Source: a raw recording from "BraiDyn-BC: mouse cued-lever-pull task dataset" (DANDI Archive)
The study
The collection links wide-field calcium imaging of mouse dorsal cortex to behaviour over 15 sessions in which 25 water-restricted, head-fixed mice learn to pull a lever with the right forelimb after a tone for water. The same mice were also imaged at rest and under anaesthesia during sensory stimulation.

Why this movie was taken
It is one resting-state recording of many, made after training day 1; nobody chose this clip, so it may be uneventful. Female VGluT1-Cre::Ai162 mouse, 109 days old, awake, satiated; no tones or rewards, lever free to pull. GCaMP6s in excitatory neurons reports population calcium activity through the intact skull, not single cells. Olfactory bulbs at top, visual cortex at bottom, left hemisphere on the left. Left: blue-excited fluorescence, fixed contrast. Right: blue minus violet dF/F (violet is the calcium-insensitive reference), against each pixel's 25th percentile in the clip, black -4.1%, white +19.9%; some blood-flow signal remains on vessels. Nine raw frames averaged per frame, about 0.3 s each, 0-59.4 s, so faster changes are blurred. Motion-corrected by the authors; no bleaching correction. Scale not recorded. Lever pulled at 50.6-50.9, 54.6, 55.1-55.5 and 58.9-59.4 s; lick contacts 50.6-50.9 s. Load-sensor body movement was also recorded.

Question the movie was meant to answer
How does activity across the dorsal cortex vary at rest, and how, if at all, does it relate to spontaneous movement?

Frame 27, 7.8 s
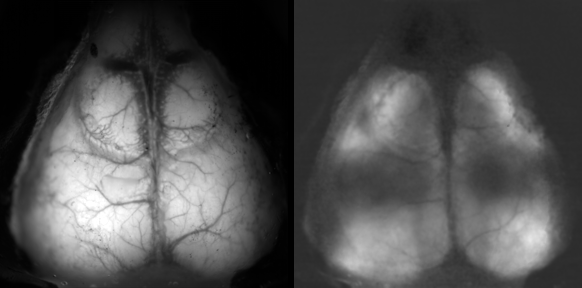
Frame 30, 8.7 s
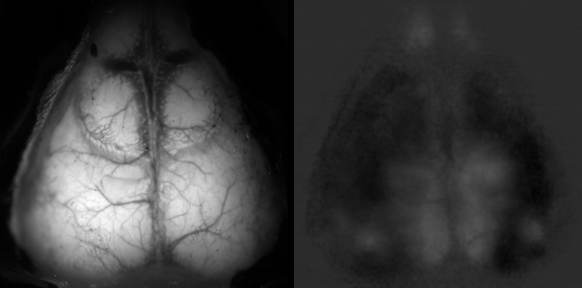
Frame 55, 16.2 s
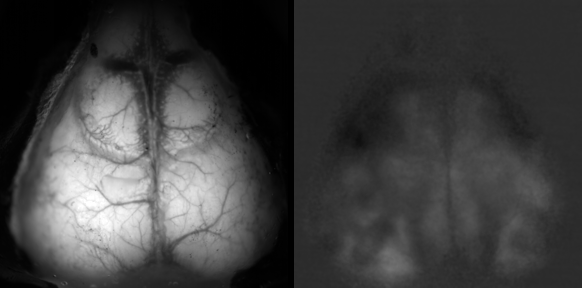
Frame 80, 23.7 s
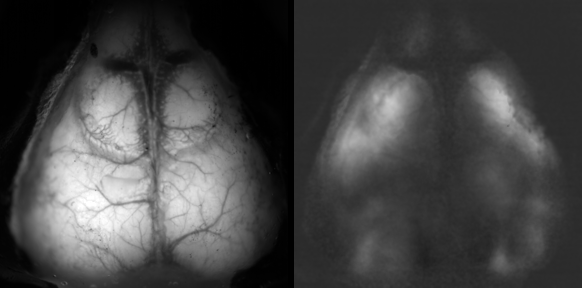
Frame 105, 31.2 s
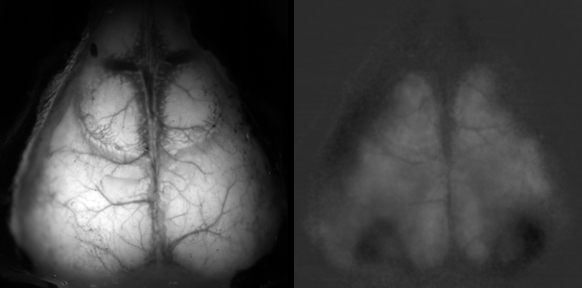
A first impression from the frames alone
Large events may fall into two classes: still-body events with the anterolateral bands, and movement events with quiet bands and active bulbs. Seen: at 7.8, 37.5 and 46.2 s the bands are strong, the paramedian patches weak and the bulbs near or below baseline, with the load sensor at about 0.6-0.7. At 42.3, 51.3 and 55.5 s the bands are quiet or weak, the patches moderately to strongly active and the bulbs bright, with raised load. Visual cortex takes part in both, so it does not separate them. Inference: two different driving systems may produce widespread activity, internal thalamocortical or neuromodulatory drive versus movement and sensory feedback. Exception: at 33.9 s load is raised (1.3 over 32-34 s) and the bands are quiet, but the patches are dark.

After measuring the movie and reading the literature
Still and moving brain events differ, perhaps gradually
In a resting mouse, big bursts of brain activity lean towards the front-side cortex when the body is still and towards probable limb cortex when it moves, much as already published; one-minute clips cannot show whether these are two separate kinds of event.

What could not be settled comes first. Whether large resting events fall into two classes is undecided. Movie by movie the band-patch index is never clearly two-humped (0 of 6), but the test is weak: with 20 events it found simulated classes 4 SD apart in 3 of 12 runs. Pooling 65 rest events gives p 0.04 in favour of two components. Tests of the proposed drives need pupil, face and respiration, which are not available.

The frames themselves are as described, 6 of 6. At 7.8, 37.5 and 46.2 s the anterolateral bands are at 8-11%, the patches at 2-3% and the bulbs near zero. At 42.3, 51.3 and 55.5 s the bands are at 0-3%, the patches at 6-16% and the bulbs at 4-7%.

Across 20 events the bands give way to patches as load rises (rho -0.50), and this repeats in 4 of 5 other movies. In the main movie it depends on few events: without the three of highest load rho is -0.21. It stays clear on that test in 2 of 5 others, and 2-s averages in the main movie show no significant relation (band minus patch -0.16).

Several results speak against a clean split. At 36.3 s, with a still body and quiet bulbs, patches exceed bands; 1.2 s later the burst is band-dominated. Bands rise at pull onset, strongly in mouse 125 and in task movie 16131068, and increase with load in both task movies. I read this as two components mixing (about 60%), against two discrete classes (about 30%).

Could processing produce it? The patterns are present in uncorrected fluorescence, so subtraction did not create them. Bulb size and late band dips may include blood flow. Each movie's own 25th-percentile baseline can make quiet areas look negative. The 0.3 s averaging and 2-s load blur onsets, and one-minute excerpts leave few movement events, so the apparent gap in the main movie may be an excerpting effect.

The biology is largely in print. PMC10592480 reports strong anterior lateral frontal fluctuations at rest, decoupled from posterior cortex, that fall before and during locomotion while hindpaw cortex activates. The dataset paper links bulb activity around pulls to pupil dilation; passages read do not analyse rest events.

One small lead is left: bulbs run against bands in 3 of 3 day-1 rest movies (r -0.22 to -0.45), not in the task; the day-15 bulb is unusable. Its cause is untested. All claims cover four mice and six one-minute clips with hand-placed regions.

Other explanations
Probabilities are for the main account; rival 3 can coexist with any of them.
1. Two discrete event classes with separate drives, as proposed. For: pooled rest index p 0.04 (n=65, within-movie scaled); main-movie 3-feature fit. Against: 0 of 5 other movies singly, transitional events, and bands that rise at pull onset: in rest mouse 125 (16130796) mean band goes 2.9 to 19%, and in task movie 16131068 -0.6 to 7.9%. About 30%.
2. Residual blood-flow signal or motion. For: bands dip to about -1.5% after movement; bulb is 17.1% raw but 7.3% corrected at 42.3 s. Against: bilateral, area-shaped, present in raw blue. About 5% as main cause; a contribution to bulbs and late dips is possible.
3. Bands reflect orofacial movement not sensed by load cell or lick sensor. Needs the face video, not available here. About 15% as a contributor.
4. Low arousal or drowsiness drives the bands, consistent with PMC10592480. Needs pupil data, not available; about 40% as the underlying cause of the component in the best reading (judgement, not measured).

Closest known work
Nearest: PMC10592480 (Cell Rep 2023; opened by passage). Same: wide-field calcium imaging of excitatory neurons in awake mice; anterior lateral frontal cortex fluctuates strongly and bilaterally symmetrically at rest, decoupled from posterior cortex, and its variance falls from more than 2 s before locomotion; hindpaw areas activate strongly and visual cortex initially. It suggests thalamocortical resonance or sleep-type activity as one source, so the internal-drive idea is also in print. Differs: locomotion and correlation states, not single events with lever or load-cell movement; passages read do not mention olfactory bulb. Left as new: only the bulbs' relation to the bands at rest, on three movies.
PMC12307678 (opened): bulb shares the time course of pupil dilation around lever pulls; not rest events.
PMC9671502 (opened by passage): limb and motor cortex activity precedes self-initiated lever pulls; no event classes in the passages read.
PMC10120783 (not opened, abstract): M2 role at spontaneous locomotion transitions.
PMC7378796 (not opened): bulb respiration locking changes with brain state.

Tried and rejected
- Two-class model without behaviour (k-means, Gaussian mixtures): not supported movie by movie, favoured on pooling (p 0.04); undecided rather than rejected.
- Power check: equal mixtures 3, 4 and 6 SD apart were found in 2, 3 and 12 of 12 runs with 20 events; 4, 4, 6 of 12 with 8; 7, 12, 12 of 12 with 65.
- "Bands are quiet in movement" as a general rule: rejected. By 2-s bin, band v load is -0.08 in the main movie, -0.57, -0.10, -0.14 in other rest movies, +0.62 and +0.64 in task. At event level in the main movie band (-0.57) and bulb (+0.53) track load, patch does not (+0.19).
- By 2-s bin in the main movie, load is also not significantly related to patch (+0.17), bulb (+0.30) or band minus patch (-0.16): evidence against a strong movement account there.
- Saturation, duplicated frames, correction-only artefact: rejected.
- Fixed band-patch delay: none in the main movie.
- Not testable: onset timing against load (2-s bins), pupil, face, respiration.

